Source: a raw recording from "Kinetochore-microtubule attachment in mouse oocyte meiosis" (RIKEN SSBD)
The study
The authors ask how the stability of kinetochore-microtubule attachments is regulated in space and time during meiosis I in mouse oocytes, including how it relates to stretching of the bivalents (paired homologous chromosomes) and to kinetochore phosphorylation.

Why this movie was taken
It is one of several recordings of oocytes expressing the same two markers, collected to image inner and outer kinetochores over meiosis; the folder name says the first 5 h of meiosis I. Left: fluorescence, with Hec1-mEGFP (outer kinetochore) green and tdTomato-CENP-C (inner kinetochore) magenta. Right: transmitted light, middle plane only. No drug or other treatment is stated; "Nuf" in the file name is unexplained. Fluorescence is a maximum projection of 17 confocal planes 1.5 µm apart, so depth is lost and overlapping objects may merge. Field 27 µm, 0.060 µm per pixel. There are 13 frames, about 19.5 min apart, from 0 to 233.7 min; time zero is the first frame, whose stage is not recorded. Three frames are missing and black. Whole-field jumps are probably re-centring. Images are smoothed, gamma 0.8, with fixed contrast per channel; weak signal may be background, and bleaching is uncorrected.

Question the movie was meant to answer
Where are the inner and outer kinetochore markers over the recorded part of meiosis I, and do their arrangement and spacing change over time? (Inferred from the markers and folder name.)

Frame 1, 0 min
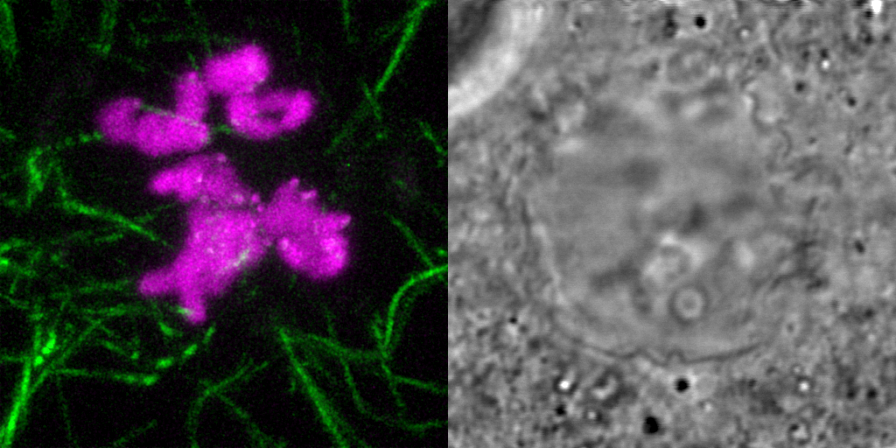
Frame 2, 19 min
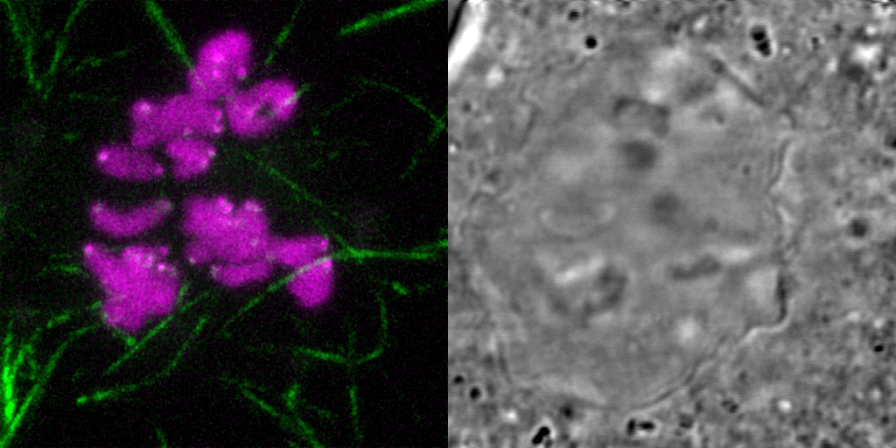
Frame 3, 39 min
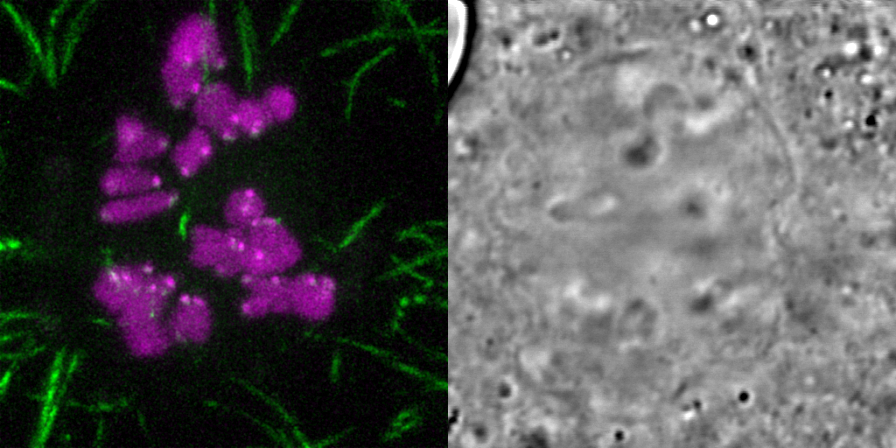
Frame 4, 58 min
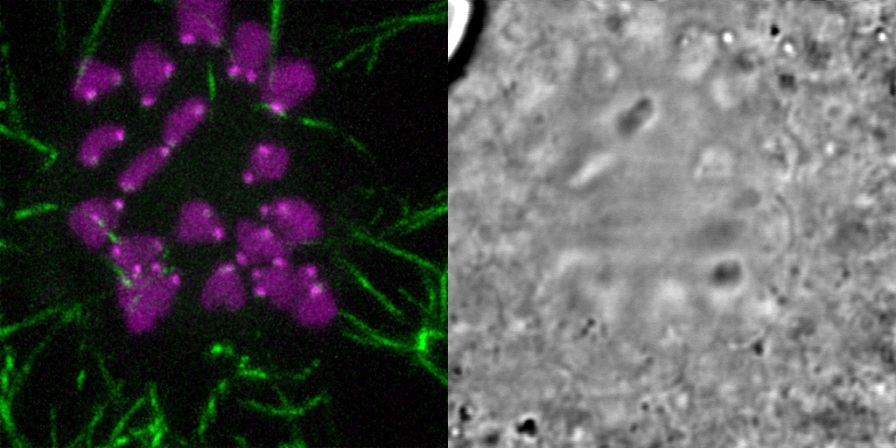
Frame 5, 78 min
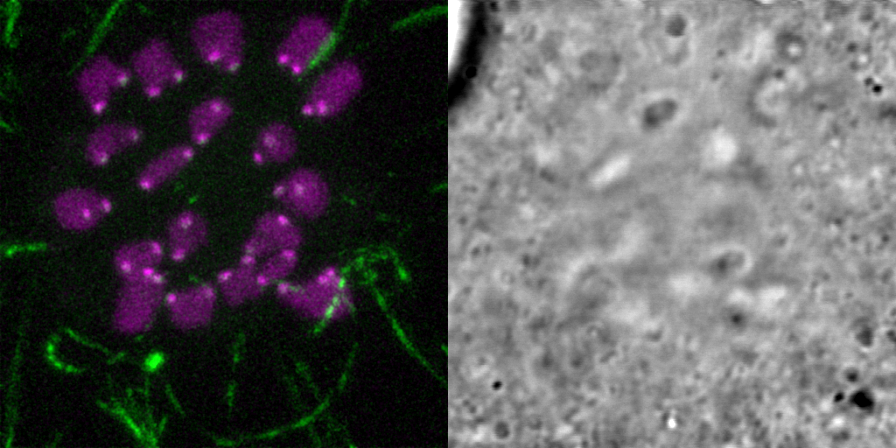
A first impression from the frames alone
Hec1-marked cytoplasmic fibres are progressively lost without a comparably bright Hec1-coated spindle replacing them. Seen: a dense meshwork of long Hec1-positive fibres surrounds the bivalents at 0-97 min, is sparse at 175 min and reduced to one long fibre and a few fragments by 234 min, while the presumed spindle region shows only a dim haze. Known: Hec1 binds microtubules, and phosphorylation of its tail lowers that affinity. Inference: if the fibres are microtubules, either tubulin shifts to the spindle, or rising kinase activity strips excess Hec1 from microtubule sides, so fibres vanish from view without disassembling. The second idea would make the fibres a readout of the same phosphorylation switch that controls attachment. Alternatively, they are Hec1 polymers that dissolve at meiotic entry. Bleaching and overexpression are caveats. The earlier notes say siblings show the same loss.

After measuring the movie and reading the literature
Hec1 cytoplasmic fibres are lost during early meiosis
In four of four mouse eggs filmed over the first hours of meiosis, a mesh of fibres glowing with a chromosome-attachment protein was almost entirely lost from the imaged region, while the spindle showed that protein only as a faint haze plus dots on the chromosomes.

What the fibres are made of, and why they go, could not be tested: there is no tubulin label, drug, arrested oocyte or Hec1 mutant in this dataset. What follows first is seen, then inferred.

Seen: in 4 of 4 oocytes filmed over the first hours, thin Hec1-positive fibres surround the chromosomes and are almost entirely lost from the imaged field. In the main movie their length falls from 122 µm to 58 µm by 97 min and about 7 µm by 214-234 min. The spindle region gains only a haze several times dimmer than a fibre, plus kinetochore dots.

The siblings include frames before nuclear envelope breakdown. There the fibres form a dense web outside the germinal vesicle; in one, long curved fibres meet at foci. In that oocyte length stays between 439 and 547 µm up to breakdown, then falls to 96 µm within an hour. The other two do not give a clean baseline: one had already fallen from 483 to 262 µm, the other swings between 262 and 531 µm. The loss spans meiotic entry, but breakdown as its start rests on 1 of 3.

Could the imaging make this? Maximum projection and black-clipping favour bright thin fibres over a diffuse haze, so they exaggerate the fibre-spindle contrast. Re-centring changes how much cytoplasm is in view, giving twofold noise. Bleaching may dim survivors somewhat, as in L1. None readily gives a more than tenfold loss of length in four oocytes while late fibres of near-early brightness remain. With 19.5-min steps, the fate of single fibres is unseen.

Inferred: the early web is most likely prophase microtubules coated with surplus Hec1, since microtubules hug the nuclear envelope at this stage. Their loss would then be the ordinary reorganisation at M-phase entry. Stripping by phosphorylation would predict even dimming; survivors instead often stay bright, but the detector prefers bright ones, so this counts only weakly against it.

Rare bright rods remain in 2 of 2 late movies. In one MII oocyte an object tumbles in view for about 14 min; in one at 5-6 h, rods drift near-rigidly. Stabilised bundles or polymer, probably from overexpression, fit better than free dynamic microtubules.

The nearest paper I opened, from the same laboratory, uses the same kind of Ndc80 constructs and does not describe these fibres in the passages read. The source paper and its Figure S2 were not available, so prior mention is possible. The finding is real, repeatable, probably ordinary, and of modest interest.

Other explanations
1. Hec1 or Hec1/Nuf2 polymers that dissolve (about 20% for the whole network; about 50% for the late rods alone). For: long-lived bright rods away from the spindle in 2 of 2 late movies. Against: aster-like, nucleus-hugging early network. Not separable without tubulin.
2. Phosphorylation strips Hec1 from microtubules that stay intact (about 12%). For: tail phosphorylation lowers affinity (established); weak spindle haze; some late dimming of survivors in L1 and main. Against: survivors in main and L2 are often as bright as the early fibres while length falls several-fold, and bright rods persist beside a dim spindle. The detector favours bright survivors, so this is weak evidence.
3. Bleaching, focus or re-centring as main cause (about 5%); they surely add noise. Against: L1 keeps its length over the first frames under the same imaging, thin fibres of early brightness persist late, and 4 of 4 oocytes agree. For: L2 falls before NEBD, L1 survivors dim partly, haze dips in L2 and L1, and repeated counts vary about twofold in L17. The refuting control, an arrested oocyte, is absent.
4. Decoration of keratin or actin (about 3%). Untested.

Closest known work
Nearest opened: PMC7253481 (passages). Same laboratory, mouse oocytes with Ndc80-mEGFP or Ndc80-sfGFP plus Nuf2 and tdTomato-CENP-C. Same reagents; passages read concern kinetochores. Left as new: the fibres and their measured loss.
PMC4501430 (passages): microtubules and MTOCs along the nuclear envelope before NEBD, reorganising after it. Same stage and geometry; no Hec1, no measured network loss in the passages read.
PMC12056248 (passages): Hec1-GFP and phospho-mutants in mouse oocytes; no fibres in the passages read.
PMC7054225 (passage): Ndc80 complexes cluster on microtubules in vitro; not oocytes.
PMC3030568 (passages): EGFP-Hec1 in human cells; no fibres in the passages read.
PMC11503394 (passages): review of oocyte cytoskeleton; no Hec1.
PMC3659288, PMC4319955 (passages): nothing on Hec1 fibres.

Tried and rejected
Bleaching as sole cause: disfavoured by L1 and by bright late survivors; not excluded without an arrested control. NEBD as the exact trigger: dropped as a claim, because only 1 of 3 siblings has a steady baseline. Kinetochore brightening as evidence against bleaching: dropped, because the automatic spot set changes from about 100 (chromatin texture included) to about 50, and L1 values fall at first (34 to 19) under one spot set. Late L17, 5-6 h and MII ridge statistics: mostly contaminated by kinetochores (high red on ridge), so not used except where red was low. Width as a thinning test: unresolved. Exponential half-times 65, 101, 37 and 64 min (main, L2, L1, L17): not used as rates, since L2 is non-monotonic and late points are near the floor. Hec1 mass balance: impossible with clipped, smoothed projections.

